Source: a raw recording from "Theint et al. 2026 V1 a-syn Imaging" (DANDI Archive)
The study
Lewy body dementias involve alpha-synuclein aggregates in cortical neurons and impaired visual perception. The authors injected primary visual cortex (V1) of Thy1-jRGECO1a mice with alpha-synuclein pre-formed fibrils, which seed aggregates, or a control solution, and imaged them awake through a cranial window over the following months, with and without visual stimuli.

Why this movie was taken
It is one of many recordings made to compare neuronal activity between groups and times. The head-fixed mouse faces a black screen 2 months after injection; the file does not say which injection it had. Two-photon imaging of upper-layer V1; the calcium indicator jRGECO1a brightens when neurons and their processes fire and does not report aggregates. Left: fluorescence, fixed contrast. Right: the same field as dF/F against each pixel's 30th percentile, black 0% to white +60%, smoothed; faint flickering grain is photon noise. The clip is an excerpt, 0 to 59.6 s, 150 frames, each averaging 4 raw frames taken at 10 Hz (0.4 s per frame). Pixels are 1.1 µm. Frames were rigidly aligned; motion in depth remains and bleaching is uncorrected. No stimulus events. Recording not selected for content; may be uneventful.

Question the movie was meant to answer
What spontaneous activity, if any, occurs in this field, where and when?

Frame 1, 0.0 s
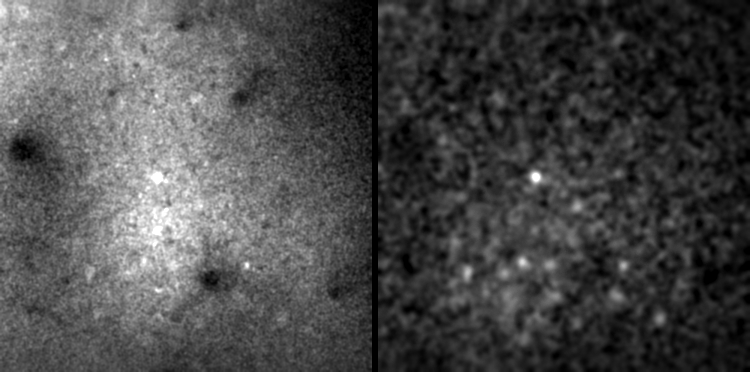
The field is upper-layer V1 in an awake mouse, where Thy1-driven jRGECO1a is carried mainly by excitatory pyramidal neurons. Their cell bodies sit in a dense neuropil of dendrites and axons, whose pooled fluorescence makes the diffuse glow; the dark patches are probably blood vessels, which contain no indicator and shade the tissue beneath them. When a neuron fires, calcium enters through voltage-gated channels and jRGECO1a brightens within tens of milliseconds. In other Thy1-jRGECO1a mice its signal then halves in 0.11 to 0.18 s (V1 layer 2/3, under anesthesia; PMC6181368), so at 0.4 s per frame a short burst should occupy only one or two frames. With only a black screen to face, activity here should come mostly from recurrent cortical input, thalamic drive and the animal's arousal or movement. Neither aggregates nor the injection type can be read from the signal.

At the start one element is strongly active: a source of cell-body size near the center, at or above the +60% limit, probably a firing soma. Several weaker spots below it suggest a few other cells or processes with raised calcium. The neuropil itself sits about 10% above its baseline across the field, most in the lower left, so pooled activity is probably raised too. One frame cannot separate a brief transient from sustained elevation, and early bleaching could lift the values.

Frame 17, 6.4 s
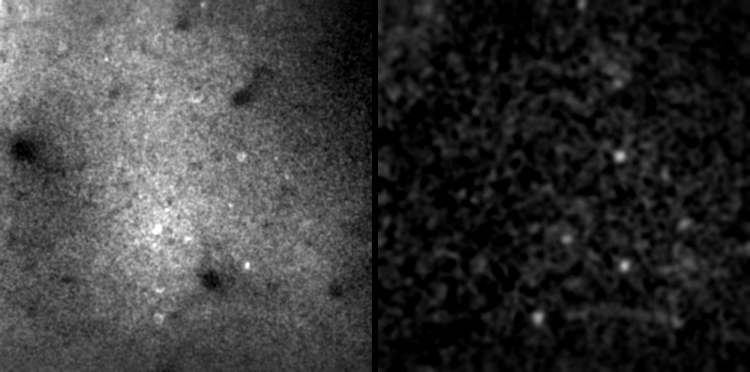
The network is firing sparsely, with different neurons taking turns and no burst that recruits most somata. The central source that was saturated at the start is back at baseline by 1.2 s, so it was a brief transient, and it rises again more weakly at 4.4 s. A cell beside the large left-hand vessel is strongly active at 3.2 and 3.6 s, only weakly raised at 4.0 and 4.4 s, then saturated from 4.8 to 5.6 s. That second episode far outlasts the indicator's decay, so the cell probably kept spiking for about a second. Of two cells near the upper-left corner, the nearer rises from 2.4 s and peaks at 2.8 to 3.2 s; the one in the corner follows at 2.8 to 3.2 s and is raised again from 4.8 s. A lower cell rises at 2.0 to 2.4 s and again at 6.0 to 6.4 s.

By 6.4 s a new handful of cells is active. Some appear as rings, as expected for somata whose nuclei exclude the indicator. A faint thin line low in the field is probably a dendrite or axon lying in the imaging plane. The neuropil fluctuates through this interval, still about 10% above baseline at 5.2 s and only 3% by 6.4 s, which probably follows pooled input more than steady bleaching.

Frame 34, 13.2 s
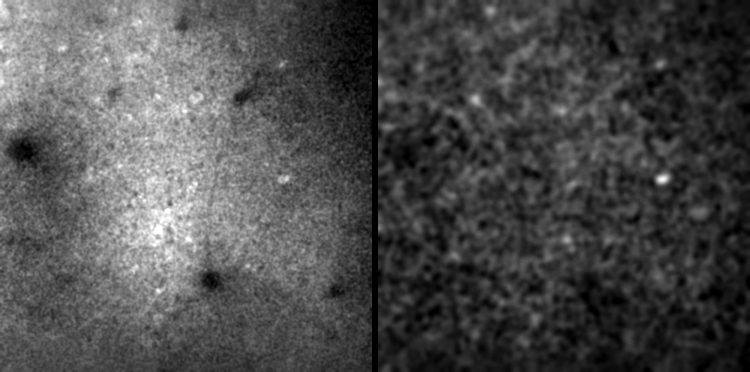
The network keeps firing sparsely, and the active set changes almost completely from moment to moment. Most cells active at 6.4 s fade by 6.8 s, as the indicator's quick decay allows. Activity then appears in a small upper-left group at 7.2 to 7.6 s, where one cell is back at baseline by 8.8 s and bright again at 9.6 s, suggesting two bursts. It passes to three neighbors on the right, two bright at 8.0 to 8.4 s and the third peaking at 8.8 s. The ring-like soma right of center that was active at 6.4 s fires hard from 10.8 to 11.6 s, joined by one of those neighbors at 11.2 s, and a neuron in the upper field flares at 12.0 s. Nearby cells that rise together may share input, but a few coincidences cannot show this.

The neuropil falls to slightly below baseline by 12.8 s, then jumps about 14% within 0.4 s in every part of the field at 13.2 s, while only a few somata are clearly active, the strongest on the right. Vessels and the fixed bright structures keep their pattern, so this is probably pooled calcium in many axons and dendrites, perhaps from a shared or arousal-linked input, rather than a population burst of somata.

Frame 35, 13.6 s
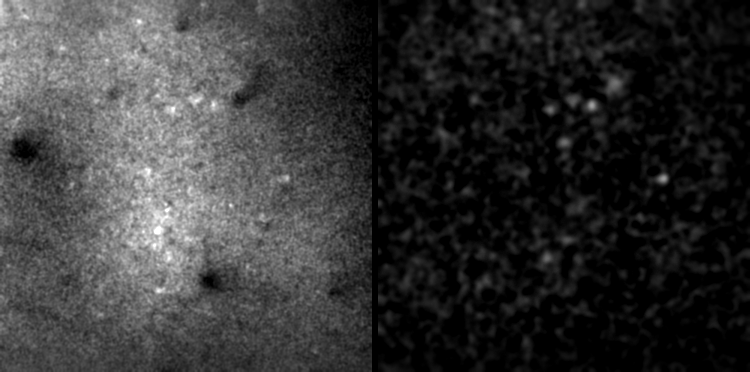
The shared neuropil rise ends as fast as it came: pooled signal drops about 11% within 0.4 s in all parts of the field, back to roughly its baseline. That speed needs no movement of the tissue, because jRGECO1a in this kind of mouse halves in under 0.2 s once firing stops (PMC6181368), and the fine structure of the field changes no more than between any two neighboring frames. A brief volley of input to many axons and dendrites, lasting no more than about 0.4 s, is therefore the simpler reading; a tiny depth movement too small to alter the fixed structures cannot be ruled out.

The strongly active cell on the right is still raised but weaker, as expected if its calcium is being pumped out after a burst. A loose cluster of cell-sized spots also brightens modestly above center, near the upper vessel. They may be neighbors firing together, or cells uncovered as the glow around them falls, and one frame cannot separate these.

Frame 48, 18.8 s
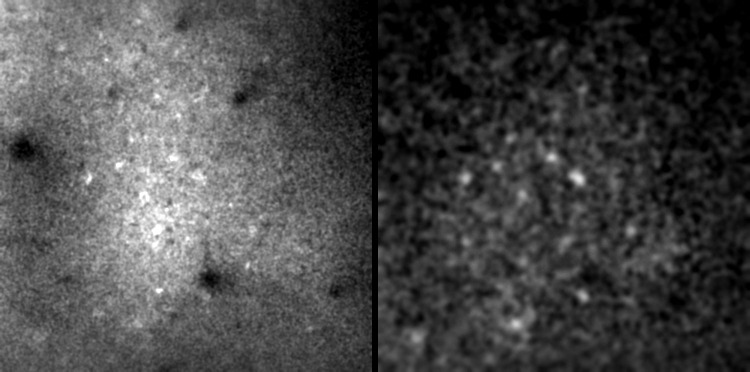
The network keeps its sparse, rotating pattern until about 18 s, then shows a synchronous moment. One neuron left of center fires hard, saturated at 16.8 and 17.2 s after being silent at 16.0 and 16.4 s, and nearly back to baseline by 18.0 s. Two saturated frames suggest a burst lasting up to 0.8 s. The rest of the field dips to about 5% below baseline at 17.2 s, so no wider event accompanied it. A different cell, lower near the center, is raised from 17.6 to 18.4 s.

By 18.8 s roughly eight cell-sized sources are raised together, the strongest above center, and the neuropil lifts everywhere, by 14% in the lower left and 6% in the upper half. A shared input recruiting local pyramidal cells with their axons and dendrites would produce this. The vessels keep their shape and the fixed structure of the field is unchanged from the frame before, so a depth shift is not needed to explain it. One source near the left vessel was already rising from 18.0 s, which makes real firing especially likely in that cell.

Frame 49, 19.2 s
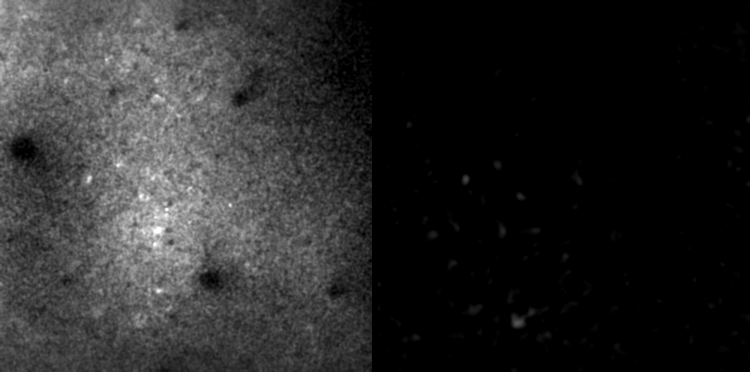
Pooled activity in the neuropil probably collapses: fluorescence falls about 18% within 0.4 s, to some 9% below baseline and by a similar amount in every part of the field. The indicator halves in under 0.2 s in such mice (PMC6181368), so the fall is not too fast for calcium to clear. The fixed bright structures, which do not vary with activity, keep their full contrast, and the vessels keep their shape. A depth shift or a loss of light would have weakened both. What has gone is mainly the diffuse signal of axons and dendrites, as if input to the local network paused together just after the synchronous moment.

A few sources stay above baseline despite the drop: the cell near the left vessel, two neighbors toward the center, and a patch low in the field. These are the best candidates for neurons still spiking or clearing calcium. The strongest source at 18.8 s leaves only a faint trace, and those beside the lower vessel and at the right disappear within one frame, as brief bursts would.

The rise and collapse together look like one short shared event, though without a calcium-independent label a small movement cannot be excluded.

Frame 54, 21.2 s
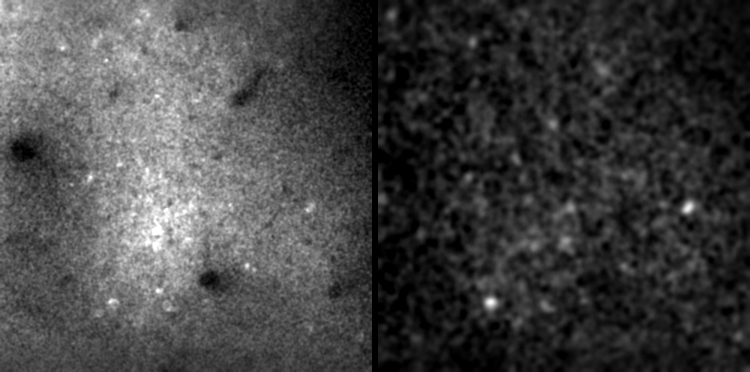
The neuropil recovers within one frame and the network resumes sparse firing. Pooled signal is back near baseline by 19.6 s and about 5% above it at 20.0 s, the upper left lagging slightly, so whatever input had paused returned quickly. Of the sources that outlasted the collapse, the low patch brightens again at 19.6 and 20.0 s and is gone by 20.4 s, so it probably fired more than once. The cell near the left vessel stays faintly raised to 20.0 s; the others are lost at once, so they are weaker evidence of firing.

Little else happens until a faint thin process, probably a dendrite or axon, appears near the lower vessel at 20.4 s only. A ring-like soma low on the left begins rising at 20.8 s and is strongly active at 21.2 s, when a cell on the right, also just rising, brightens sharply. These two probably fired bursts. The neuropil lifts by about 7% across the whole field at the same time, which suggests shared input.

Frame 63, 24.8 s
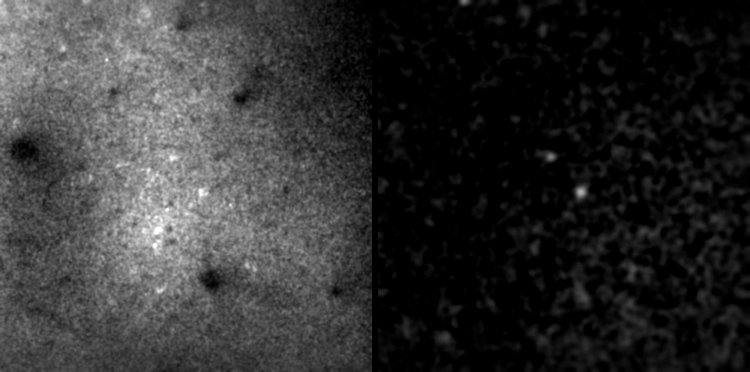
Several bursts run down over this interval, and one central neuron probably fires twice. The low-left soma stays bright at 21.6 s, fades stepwise to a moderate level at 22.4 s and is gone by 22.8 s, and the right-hand cell follows much the same course. Those tails far outlast the indicator's decay, so both cells probably kept firing at a falling rate for about a second. A source lower near the center saturates at 21.6 s only, the strongest brief burst here.

A neuron above it is raised from 21.6 to 22.4 s, near baseline from 22.8 to 24.4 s, and bright again at 24.8 s while the field around it is dim, which favors renewed firing. In between, three upper sources rise together at 24.0 s, perhaps through shared input.

The neuropil is near baseline from 22.4 to 23.2 s, lifts by 5 to 10% in every part of the field at 23.6 and 24.0 s, and is back by 24.8 s. The fixed structures hold their pattern through this swing, so pooled input that rose and fell with those three cells is likelier than displacement.

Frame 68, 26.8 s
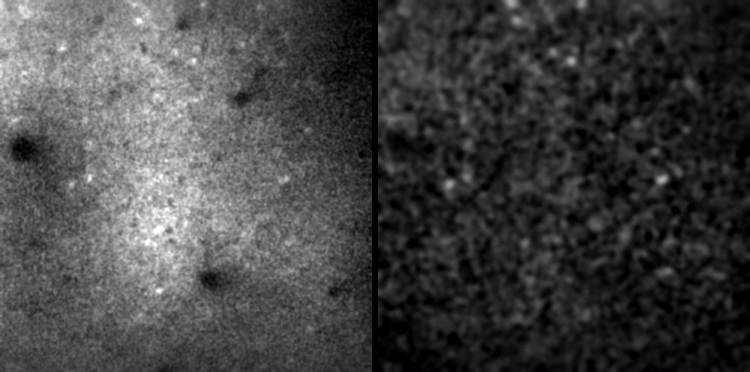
The network continues its sparse relay of single-cell bursts while the imaging plane drifts slowly. The central neuron dims from 24.8 to 25.2 s and is nearly gone by 25.6 s even though the field around it does not darken in step, so its calcium was probably being cleared after firing. Its upper-left neighbor stays up through 25.2 s before fading. A neuron left of center then brightens abruptly at 26.0 s and is weaker at 26.4 s, when another cell closer to the left vessel flares; that one is nearly lost by 26.8 s. Their staggered timing fits separate bursts rather than one shared event.

A source below that second cell is weakly raised from 25.2 to 26.8 s, longer than one brief transient. Repeated firing could do this, but so could the drift, which over these two seconds brings slightly different structures into focus. At 26.8 s a right-hand cell rises.

The neuropil lifts by about 7% in every part of the field between 26.4 and 26.8 s. That is much quicker than the drift, so pooled input probably drives most of it.

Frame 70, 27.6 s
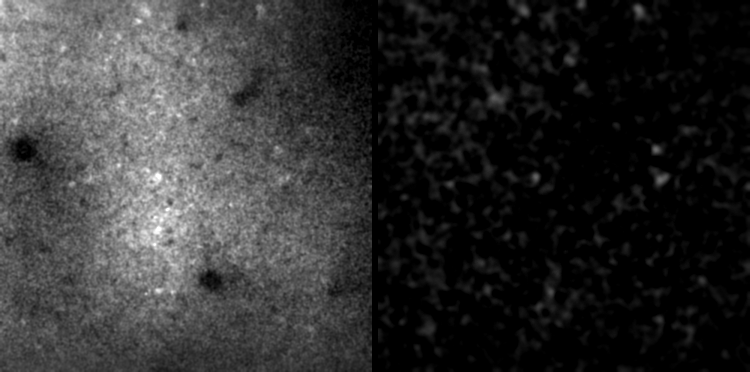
The network stays in sparse firing as the shared neuropil lift ends. Pooled signal falls about 7% within 0.4 s by 27.2 s and slips just below baseline by 27.6 s, with a weak remnant at upper left. This is the time course expected when common input stops and calcium clears from axons and dendrites. Neighboring frames keep the same vessel and cell pattern, so the darkening reads as a modest quieting rather than a loss of focus.

The source near the left vessel stays raised at 27.2 s while its surroundings dim, then fades. That favors real firing in this cell, probably repeated, though the slow drift seen over the preceding seconds could have helped it into view. The right-hand cell and a neighbor just above it remain modestly raised through 27.6 s, suggesting further spikes, since calcium from a single burst should have cleared by then. One central source and one lower source brighten weakly at 27.2 s; by 27.6 s the first is gone and the second faint, as a different central cell rises. These are probably small, separate transients.

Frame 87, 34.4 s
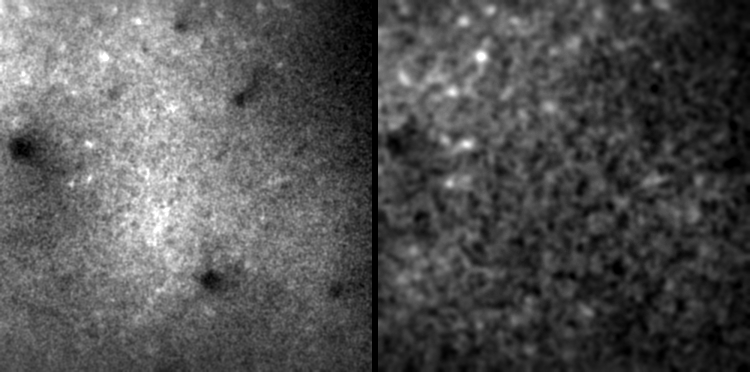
The network passes through a deep lull and ends this interval with its largest shared activation so far. At 28.8 s pooled fluorescence falls about 12% in one frame, to 13 to 16% below baseline in every part of the field, and stays low at 29.2 s. The fixed bright structures barely lose contrast and the cell pattern matches the frames around it within noise, so the axons and dendrites probably fell quiet together; a pause in common drive, perhaps a change in arousal, could cause this. Sparse firing resumes from 29.6 s, with cells near the left vessel and low in the field raised at 29.6 to 30.0 s, two others left of center at 32.0 s, and two low cells at 33.2 s.

At 34.4 s six or seven cell-sized sources are bright together at upper left and beside the left vessel, and the neuropil jumps within 0.4 s by 20% above baseline there and at least 10% elsewhere. The strongest was near baseline at 34.0 s, so it probably fired a burst. Shared input recruiting this cluster is the likeliest cause. The plane also begins to drift slowly about now and may help some cells into focus, but it moves too gradually to produce the jump.

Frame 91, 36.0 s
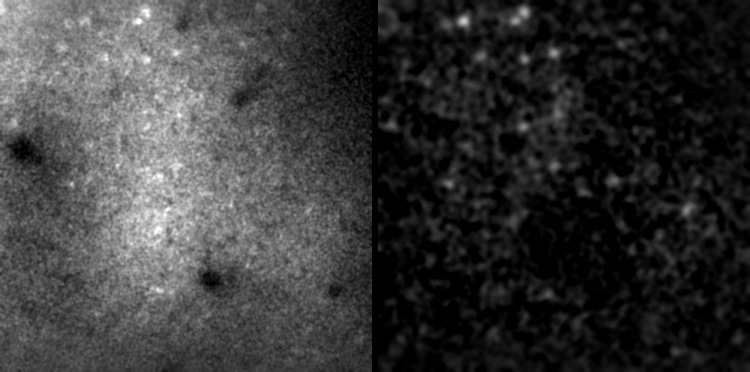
Activity passes from the upper-left cluster to new cells, in one of the busiest stretches so far. The strongest upper-left neuron weakens at 34.8 s and is lost by 35.2 s. A cell beside the left vessel instead stays bright as the neuropil falls, and at 35.2 s its immediate neighbor saturates beside it. Both are about half as bright at 35.6 s and near baseline by 36.0 s, so real firing probably drove this pair, perhaps through shared local input.

Also at 35.2 s, a neuron below and right of the upper vessel saturates after a weak start at 34.8 s, halves by 35.6 s and is gone by 36.0 s, a brief burst. Close neighbors at the top edge brighten at 35.6 s and remain raised at 36.0 s while the neuropil falls back toward baseline, which again supports firing.

The imaging plane drifts over this interval: the fine pattern of the field departs further from its usual form than in the preceding half minute, most at about 35 s. Some of the many small sources that appear may therefore be cells coming into focus. The neuropil's 6% fall at 36.0 s follows the end of the shared activation and needs no further displacement.

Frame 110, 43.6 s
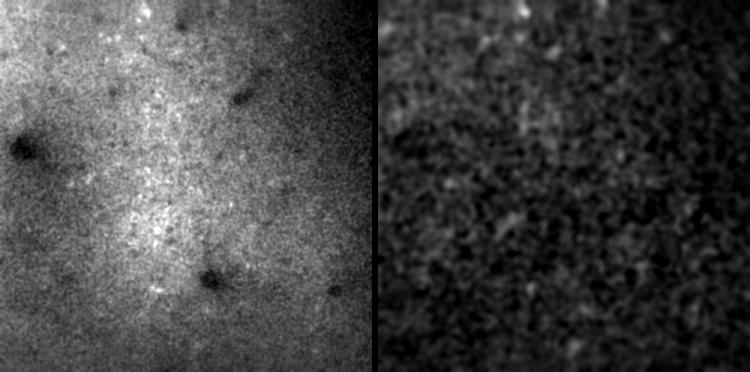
The network first stays unusually busy, then goes through two deep field-wide lulls. A ring-like soma left of center saturates at 36.8 s and a cell beside the lower vessel at 37.2 s; both are nearly gone by 38.0 s, which fits separate short bursts. The top-edge neighbors brighten strongly at 37.6 and 38.0 s, and one of them, with a cell toward the left vessel, stays raised to 38.4 s while the neuropil falls. More cell-sized sources are up at 38.0 s than at any earlier time, but the plane has drifted slowly since about 34 s, so some may only have come into focus.

At 38.8 and 39.2 s pooled fluorescence sinks to about 17% below baseline everywhere and almost every source fades with it. The fixed bright structures keep their contrast, so the axons and dendrites probably fell quiet together, with at most a small movement added. Firing returns by 40.0 s in central neighbors and a cell to their right, and a low-left neuron bursts at 40.8 s. One of the central cells fades, then rises again at 42.0 s and stands almost alone at 42.4 s as a second lull begins, deepest at 42.8 s. The neuropil is back by 43.6 s, strongest at upper left, with one bright top-edge cell.

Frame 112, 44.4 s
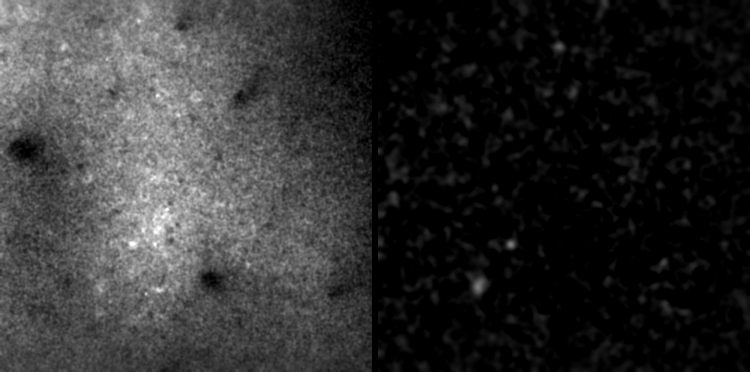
The shared lift drains away unevenly over 0.8 s, and a low-left neuron fires through it. The neuropil returns to baseline at the right and in the lower field by 44.0 s, holds about 7% above it at upper left, then settles at or just below baseline everywhere by 44.4 s. A fall that moves across the field like this suits pooled activity ending at different times in different parts of the local network; vessels and fixed structures stay as they were. It is a return to baseline, not one of the deep lulls.

A low-left cell, not evident at 43.6 s, brightens at 44.0 s and stays modestly raised at 44.4 s against the darkened field, which favors real firing. A smaller central source stands out only at 44.4 s, a candidate for a fresh burst.

Several small central sources rise at 44.0 s and are lost at 44.4 s, among them the one that was saturated in the first frame. They are probably brief transients that ended with the shared drive. The top-edge cell is weak at 44.0 s and lost by 44.4 s.

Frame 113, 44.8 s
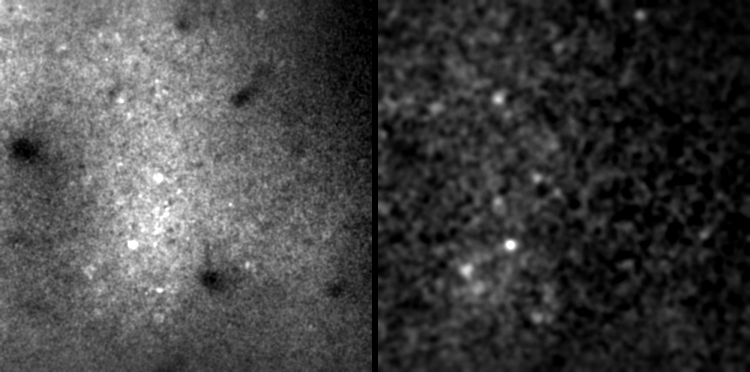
One central neuron is probably firing a burst: the small source that appeared at 44.4 s reaches the +60% limit. It began rising while the field was dark and now far exceeds the modest lift around it. Calcium entering with further spikes within these 0.4 s explains that best.

The low-left cell holds its level, though the brightening neuropil around it makes it stand out less, so it is probably still firing. Its immediate upper-left neighbor rises sharply, a separate burst following closely or a response to the same input. A source toward the upper left, well above this pair, brightens strongly as well.

The neuropil rises by about 10% over the left half of the field and only about 4% on the right. Vessels and fixed structures keep their pattern, so this is probably pooled activity strongest on the side where most of the active cells lie. Weaker spots near the center, top edge and below the lower vessel appear with it; some may be firing, but a single frame in a brightening field cannot settle which.

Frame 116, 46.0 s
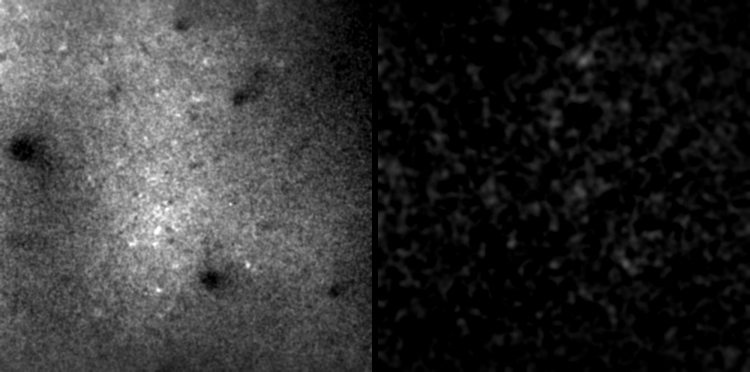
The network fires a short relay of bursts on top of a shared lift, then returns to baseline. The upper-left of the two low-left neighbors reaches the +60% limit at 45.2 s with a short extension toward the center, perhaps a proximal dendrite, and the other neighbor brightens further beside it. The first rise far exceeds that of the surrounding neuropil, which supports a real burst, and it weakens by 45.6 s as calcium clears.

The central neuron falls by 45.2 s but is still raised at 45.6 s, longer than the indicator's decay alone would allow, so a few further spikes are likely. Above it another source saturates at 45.2 s and is much weaker 0.4 s later. It lies exactly where the dominant source of the first frame was, so the same neuron is probably firing again. A thin slanted process, probably a dendrite or axon, appears beside it only then, but the frames do not show that they are connected.

By 46.0 s the neuropil has dropped from 10% above baseline to about its baseline level across the field and the bursts are over. Shared input that ended after about a second would leave this picture.

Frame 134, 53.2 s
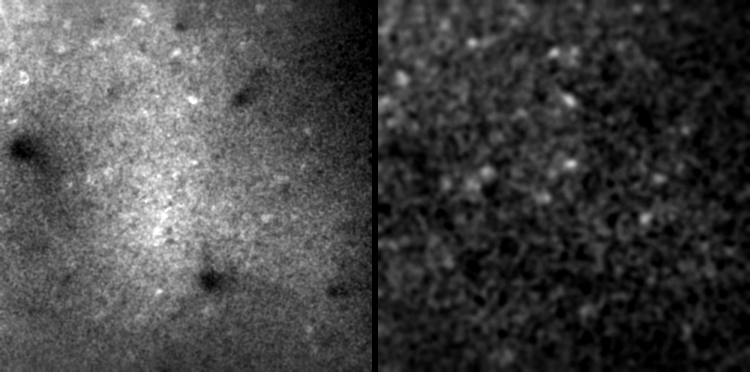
The network drops into a brief lull, recovers, and two touching neurons near the center then fire in alternation. At 46.4 s pooled fluorescence is about 11% below baseline everywhere, with the fixed structures unchanged, and by 46.8 s it has rebounded by 16%, so a short pause in shared input is likely. A source left of the upper vessel saturates at 47.2 s with a short extension, perhaps a process or adjoining cell, and stays raised to 48.4 s.

Of the touching pair, the left one, at the site of the dominant source of the first frame, is raised first at 48.0 s. The right one follows at 48.4 s and peaks at 48.8 s, both are up at 49.6 s, and by 50.8 s only the left remains, at the +60% limit. Without a matching neuropil rise, this supports repeated real bursts. Shared input or a direct synapse could link them, but one sequence cannot show that.

At 52.0 s the neuropil is simply at baseline, with one top-edge cell weakly raised. By 53.2 s about ten sources rise together and the neuropil lifts 5 to 12%, most at upper left. Shared recruitment is likely, but the plane also drifts slowly from about 52 s, so some of these cells may be coming into focus.

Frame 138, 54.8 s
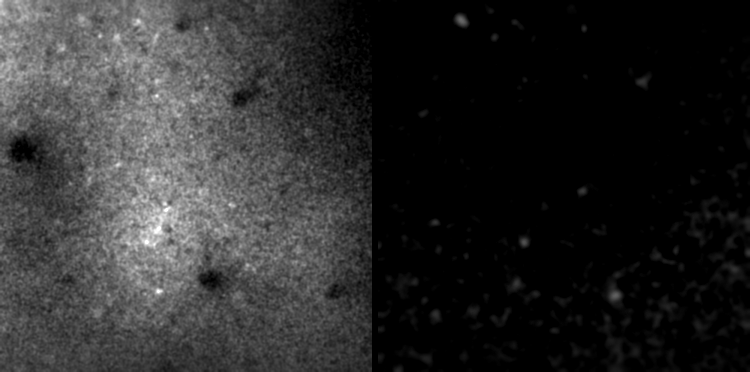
The network continues its relay of short, single-cell bursts, then pooled activity collapses. At 53.6 s, two neurons come close to the +60% limit, one at upper left and one between the left and upper vessels, and a third near the top edge is nearly as bright. They fire as the neuropil dims and most sources from 53.2 s disappear, so these are probably real bursts. The first two weaken by 54.0 s and are near baseline by 54.4 s. The upper-left one lies beside the ring-like soma seen at 53.2 s, so activity passed between neighbors there.

A central cell raised at 53.2 s is weak at 53.6 s and stronger at 54.0 s, suggesting two bursts. Two top-edge cells flare at 54.4 s; at 54.8 s the left one is still modestly raised and the right almost gone.

By then the neuropil has fallen about 14% within 0.4 s, from 7% above to 7% below baseline, least at lower right. The vessels and fixed structures match the previous frame, so a sudden loss of shared drive to axons and dendrites is the likelier cause. A slow drift of the plane since about 52 s continues underneath but is too gradual to make this step.

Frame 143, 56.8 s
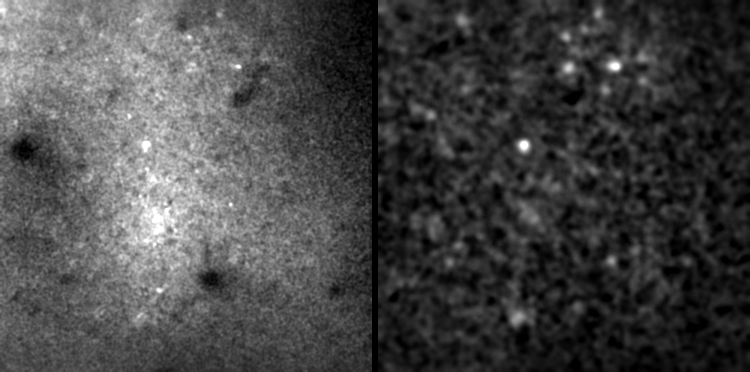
After a lull of just over a second, the network shows two strong, probably near-simultaneous bursts. From 55.2 to 56.0 s the neuropil sinks stepwise to about 17% below baseline and almost no cell stands out. Pooled activity probably ebbed over these frames. The fixed bright structures keep over 90% of their contrast while the diffuse glow falls further, though the fine pattern changes slightly more than in earlier lulls, so a small movement may add to it.

The neuropil is back at baseline by 56.4 s and 6 to 11% above it by 56.8 s. Only then do two compact sources, at most faint 0.4 s earlier, saturate: one between the left and upper vessels, the other just above the upper vessel. The first is the safer burst, being cell-sized and far from any vessel. The second is smaller than most active somata here, perhaps a dendrite or a soma cut near its edge, and a weaker cell well to its left rises with it. A low cell rises modestly.

A quick return of shared drive after the lull would explain why cells and neuropil brighten together.

